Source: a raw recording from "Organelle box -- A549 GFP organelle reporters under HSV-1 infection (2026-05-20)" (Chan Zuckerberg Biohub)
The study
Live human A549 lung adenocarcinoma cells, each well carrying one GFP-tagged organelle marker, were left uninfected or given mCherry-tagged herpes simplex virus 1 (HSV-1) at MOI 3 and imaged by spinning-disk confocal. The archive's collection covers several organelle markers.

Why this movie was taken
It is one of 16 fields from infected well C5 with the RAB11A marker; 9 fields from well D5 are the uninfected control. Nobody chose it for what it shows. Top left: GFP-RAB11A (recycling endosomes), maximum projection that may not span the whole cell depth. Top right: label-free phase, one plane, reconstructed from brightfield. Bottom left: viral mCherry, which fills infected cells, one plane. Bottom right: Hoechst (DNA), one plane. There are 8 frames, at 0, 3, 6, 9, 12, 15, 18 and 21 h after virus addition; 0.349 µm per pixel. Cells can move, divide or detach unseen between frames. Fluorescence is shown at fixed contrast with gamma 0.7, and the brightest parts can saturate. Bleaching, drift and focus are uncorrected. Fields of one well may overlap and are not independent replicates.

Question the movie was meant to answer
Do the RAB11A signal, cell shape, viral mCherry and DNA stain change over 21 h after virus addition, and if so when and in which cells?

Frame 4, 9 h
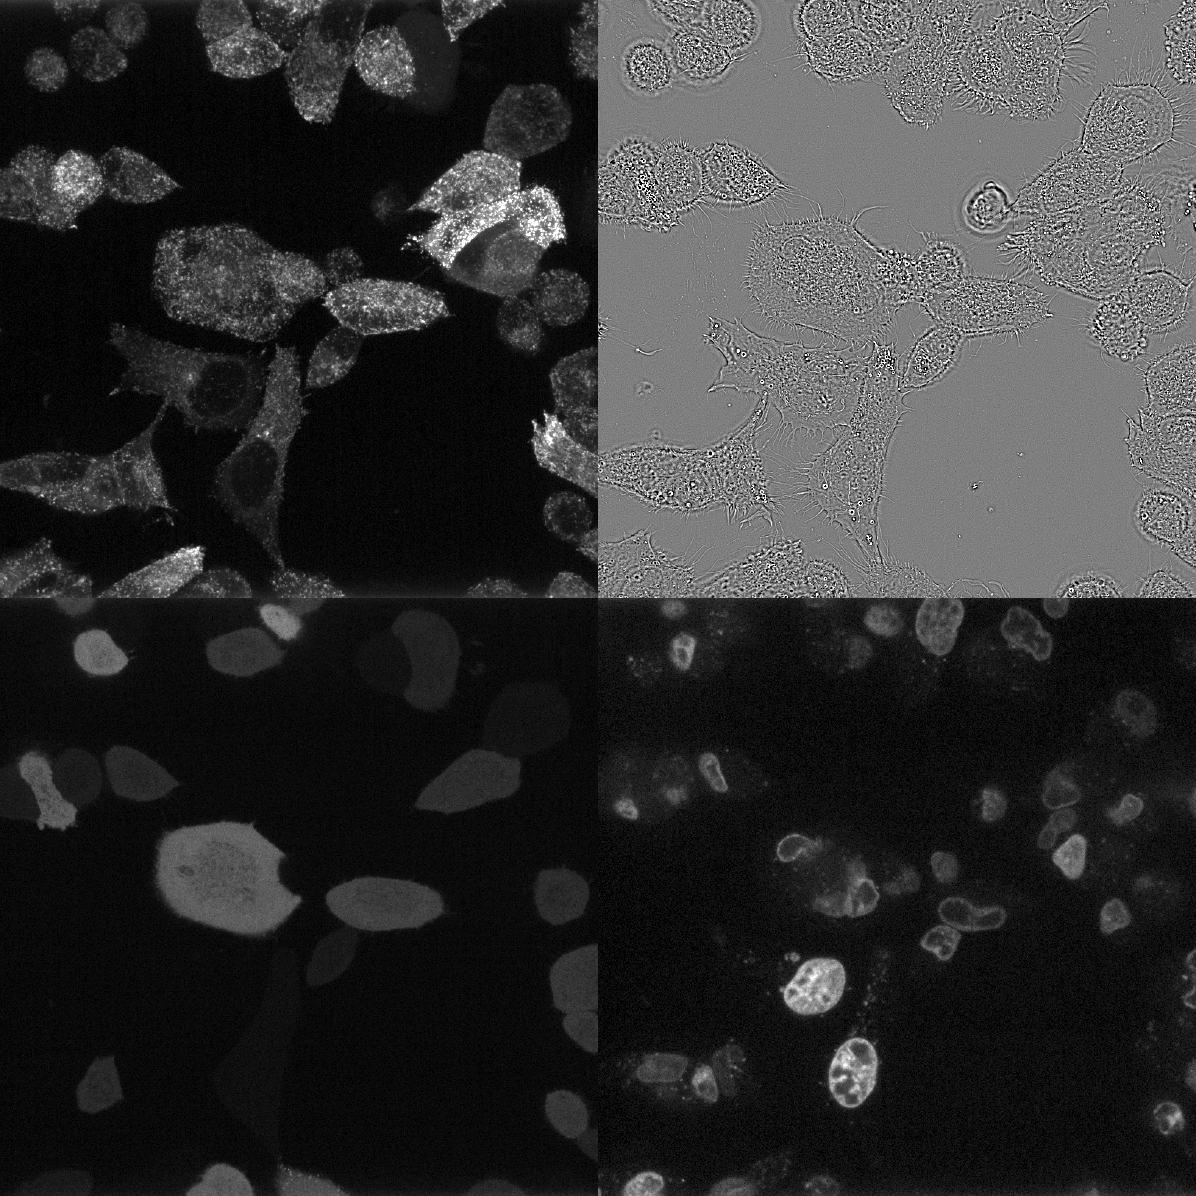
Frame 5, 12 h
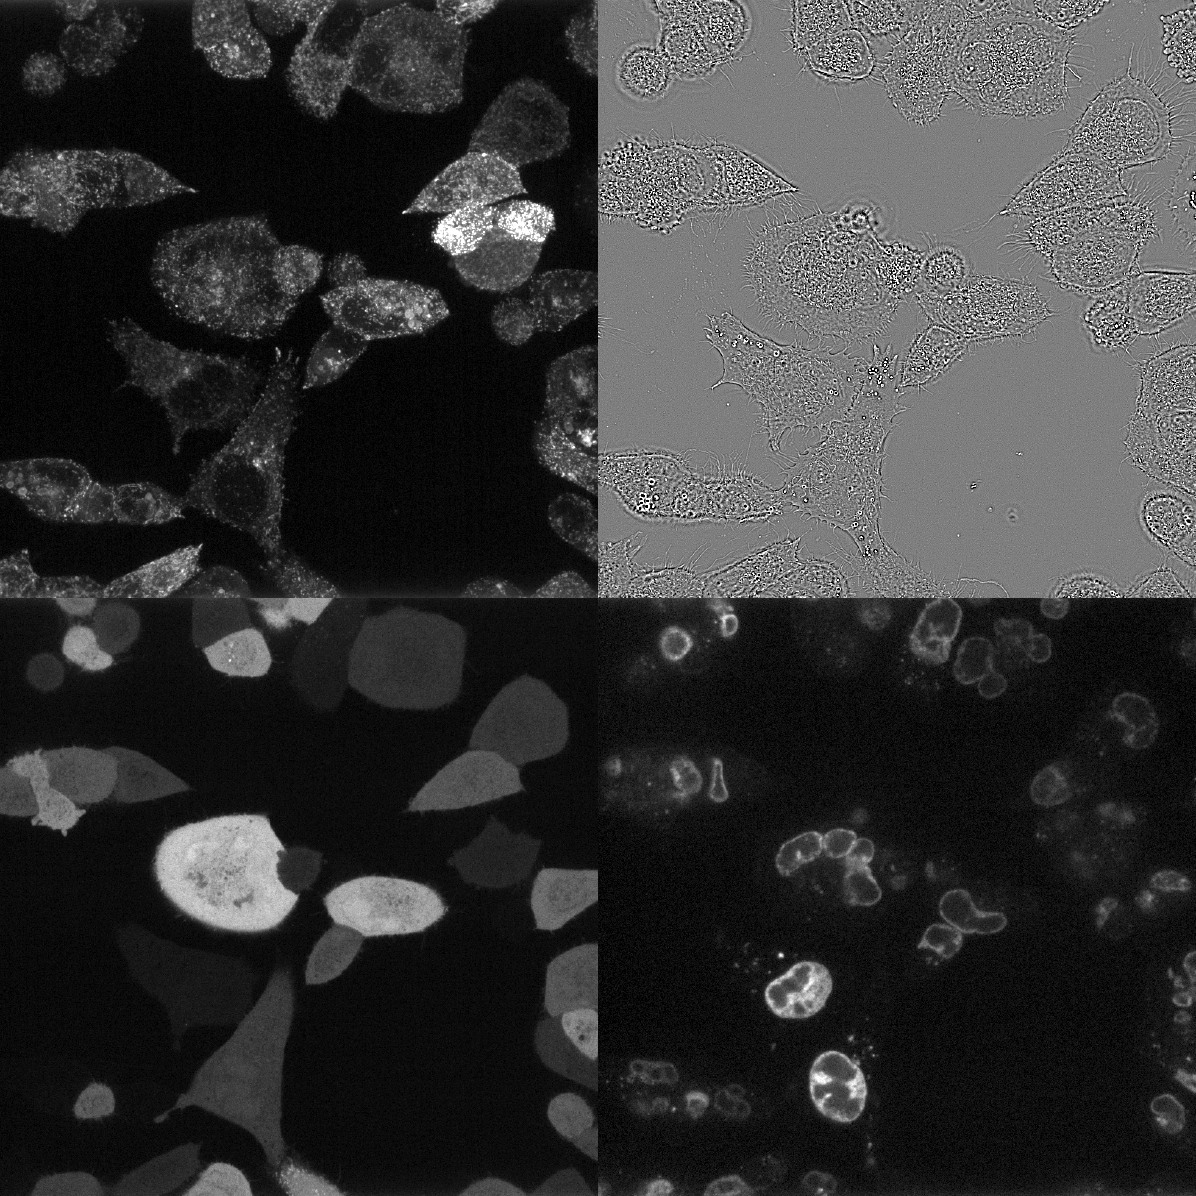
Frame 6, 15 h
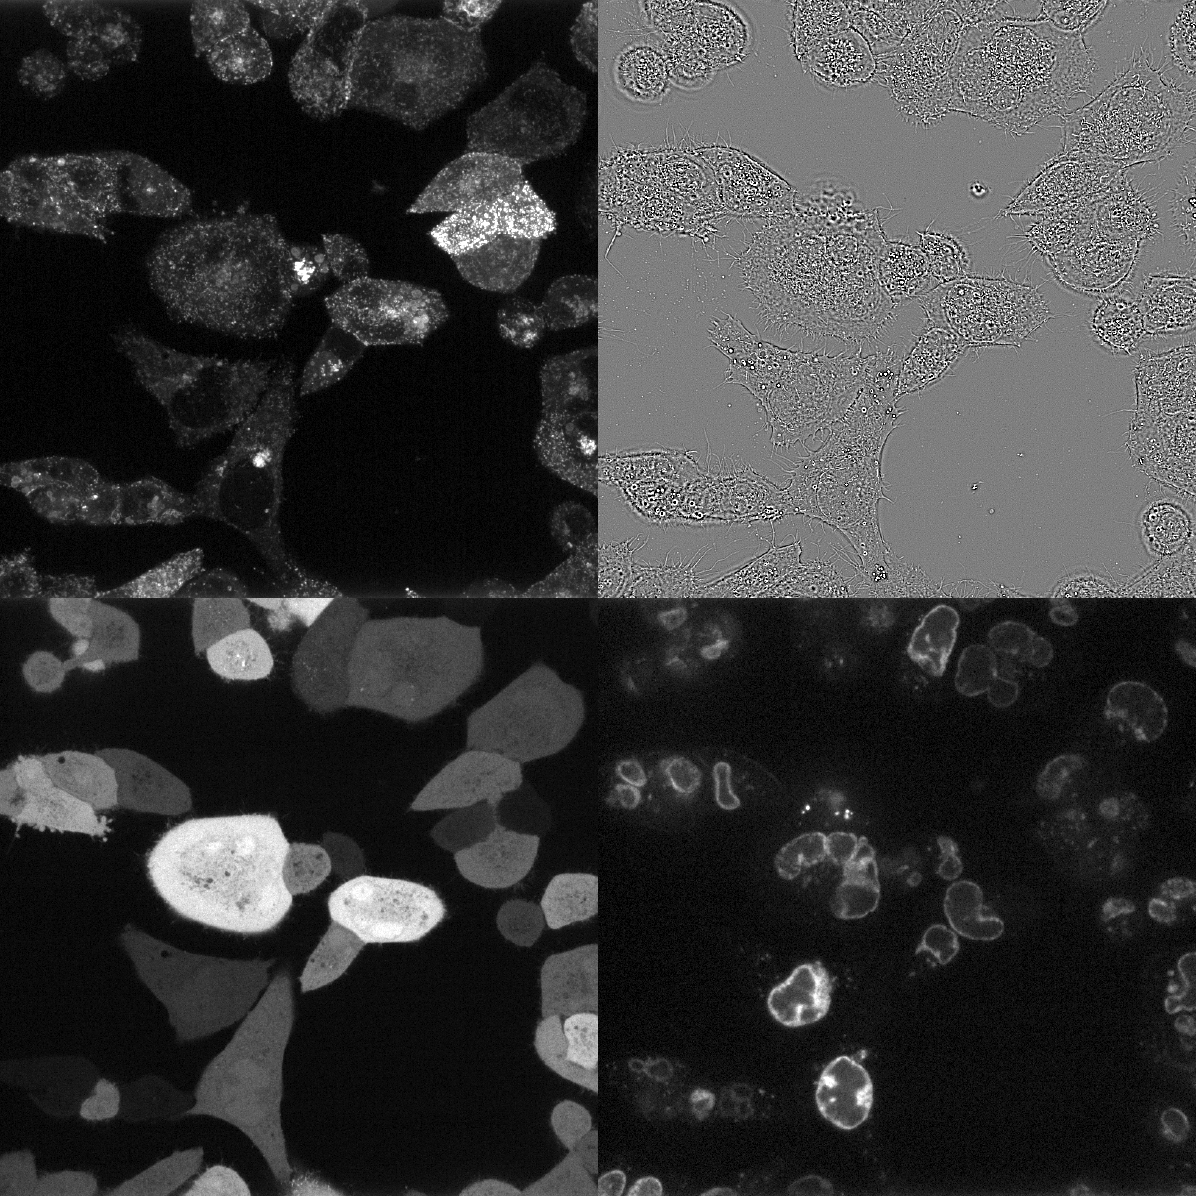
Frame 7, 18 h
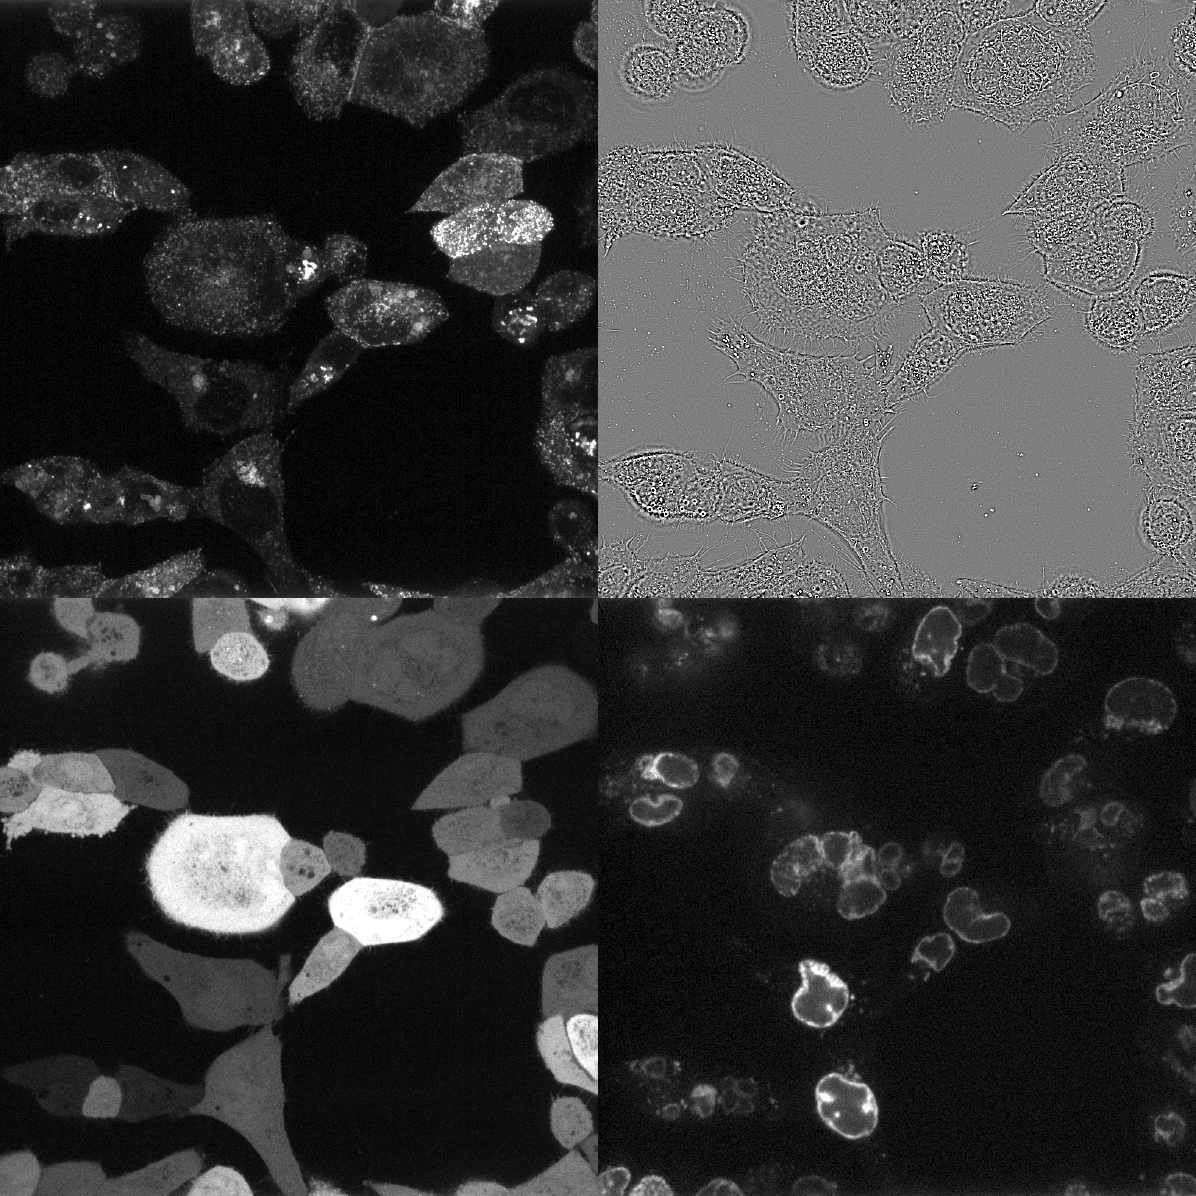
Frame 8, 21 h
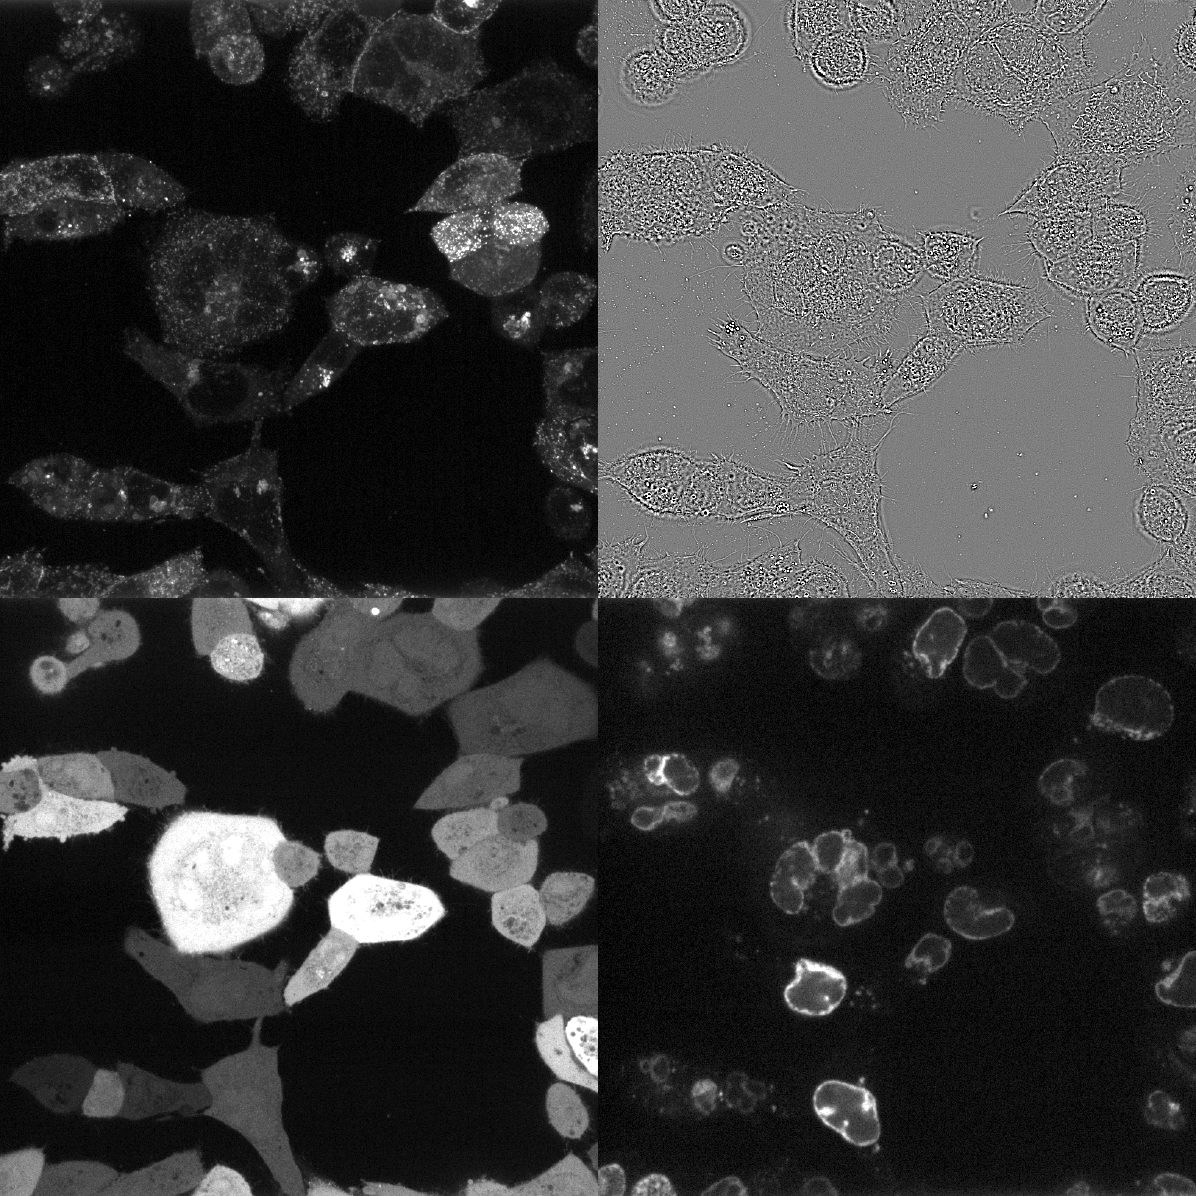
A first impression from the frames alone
Nuclei reorganise heavily while viral mCherry is absent or faint, and the reporter then levels off low. Seen: at 9 h both nuclei already have Hoechst-poor areas, while the upper cell has no detectable mCherry and the lower is only faint. The areas enlarge to about half of the upper nucleus and 60% of the lower by 15 h. mCherry in both cells stays far below that of the mass and spindle cell and barely changes from 18 to 21 h. Known: growing HSV-1 replication compartments displace host chromatin. Inference: compartment growth and reporter accumulation may be uncoupled in these cells, through a block in late gene expression, reduced translation or faster reporter loss. Dilution in a large cell is a weak explanation because the mass is larger and much brighter.

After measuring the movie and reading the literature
Viral reporter appears around when nuclei clear
In two herpes-infected cells the host DNA is pushed aside while the virus's red reporter is still very faint, but the reporter then rises steeply and ends within the range of neighbouring infected cells, so no special block has to be assumed.

During productive HSV-1 infection viral replication compartments swell and push host chromatin to the nuclear rim. The reader proposed that in two spread cells this ran ahead of, and became uncoupled from, the viral mCherry reporter. The deciding tests (compartment marker, late-protein stain, cell volume) cannot be run here, and the reporter's promoter is not recorded.

Seen: the lower nucleus is 32% Hoechst-poor at 9 h with mCherry at 6 of 1000; the upper reaches 34% at 12 h with mCherry at 19. By 15 h they are 65% and 52% cleared. For the upper cell, clearing at 9 h is within the control range, so heavy reorganisation without reporter holds for neither cell strictly: the lower already has faint mCherry.

mCherry then rises steeply in 2 of 2 cells, to 143 and 174 at 21 h, the 17th and 29th percentiles of 24 scored infected nuclei. The flat last interval is common: 10 of 21 other linked nuclei changed by 10% or less. The reader's contrast was with some of the brightest cells in the field.

Several measurements lean the reader's way. Only 2 of 13 cleared nuclei at 9 h had mCherry below 10, one being the reported cell; at 12 h 3 of 28. At matched clearing the two cells are dim, with 1 of 5, 3 of 16, 2 of 6 and 2 of 13 others dimmer. Late reporter level is unrelated to cleared area (rho -0.03 at 21 h). These show a low, variable amplitude; they do not show a block.

Whether clearing or mCherry comes first depends on the cutoffs. At 0.25 and 10, the split among 15 tracked nuclei is 3 clearing first, 7 same frame, 5 mCherry first; other cutoffs shift it either way. At 9 h the two measures correlate (rho 0.65, n=48). One nucleus in C5_3 shows the same sequence, 4, 81, 204, 341.

I therefore read the cells as slow-to-average members of a variable population (inference). Nearest known: chromatin displacement by growing compartments filmed with Hoechst (PMC6832731), with variable late-reporter timing (PMC10901367) and mixed stages at MOI 3 (PMC7948757). What is left is a per-cell comparison in A549.

A better candidate for the reader's idea is one C5_11 cell with two cleared nuclei and mCherry creeping from about 15 to 29 over 12 h; one cell, cause untested.

Processing: Hoechst and mCherry are single planes, so projection is not the source; bleaching lowers Hoechst overall but uninfected nuclei do not clear. Limits: one infected well, possibly overlapping fields, selected convex nuclei, unchecked automatic links.

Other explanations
1. Block in late genes, reduced translation or reporter loss in these cells. For: dim at matched clearing, about 5-fold or more below the brightest cells, flat 18-21 h, lower cell falls 12% from 15 to 21 h. Against: mCherry rose 7-fold (upper, 12-21 h) and 33-fold (lower, 9-15 h), levels lie within the well's range, and 10 of 21 other nuclei were also near flat. About 10%.

2. Detection limit and 3-h sampling produce the apparent 'nucleus first'. For: detection is about 1 in 1000, and the lower cell's signal grew 19-fold in one interval; order depends on cutoffs. About 70% as a contributor.

3. Thin section or dilution. The bright mass is larger (about 1,430-2,150 against 930-1,220 square micrometres), so area dilution is weak; thickness is unmeasured. About 15% as main cause of the brightness gap.

4. Fewer active viral genomes or later start than in the mass. Untested; about 50% as a contributor.

5. Hoechst fading, focus or display. Total Hoechst falls about 45% from 0 to 21 h, but the measure is relative within each nucleus and controls do not clear. Hoechst and mCherry are single planes, not projections, so projection cannot create or hide holes; a single plane can miss part of a nucleus. Gamma was undone. Under 3% as the cause.

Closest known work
Nearest: PMC6832731 (opened, passages). Live Vero cells, Hoechst and EYFP-ICP4: compartments enlarge and coalesce while chromatin moves to the periphery. Same nuclear change; differs in cell line and in having no cell-filling reporter. What is left as new is only a per-cell comparison of clearing with a cell-filling mCherry in A549, with no new principle.

PMC10901367 (opened, passages): late reporter follows the early one by about 6.6 +/-1.8 h in single neurons, weak correlation (R2 0.23). Same heterogeneity; no nuclear morphology in the passages read.

PMC7948757 (opened, passages): gC-mCherry marks later stages; mixed stages at MOI 3. Stages set by reporters, not chromatin, in the passages read.

PMC6570482 (opened, passages): viral transcripts range from 1% to over 30% among highly infected cells. Same spread of expression; clearing against reporter over time not seen in the passages read.

PMC5378911 and PMC5138200 (abstracts only): chromatin marginalisation; limited number of genomes starting expression per cell.

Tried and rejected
- A check failed (missing library), redone in a check.
- Whole-cell integrated mCherry: the upper-cell mask at 18 h merged with neighbours (2,126 square micrometres), so nuclear means were used.
- The interior-hole measure fails once the clear area dominates (lower 15 h reads 0.36); used only for early frames.
- Order of onset: recomputed with 25 cutoff pairs; unstable, so no order is claimed.
- Scoring keeps single, convex nuclei and drops lobed ones; n falls to 24 at 21 h, so the comparison group is selected. Tracks are nearest-neighbour links, not hand-checked; some clearing reverses in a track (for example C5_11, 0.41 at 3 h then 0.01), which suggests touching-nuclei or segmentation errors.
- Infected fields also gave 3% and 4% of nuclei over the clearing cutoff at 3 and 6 h; the 3 h case is of that kind.

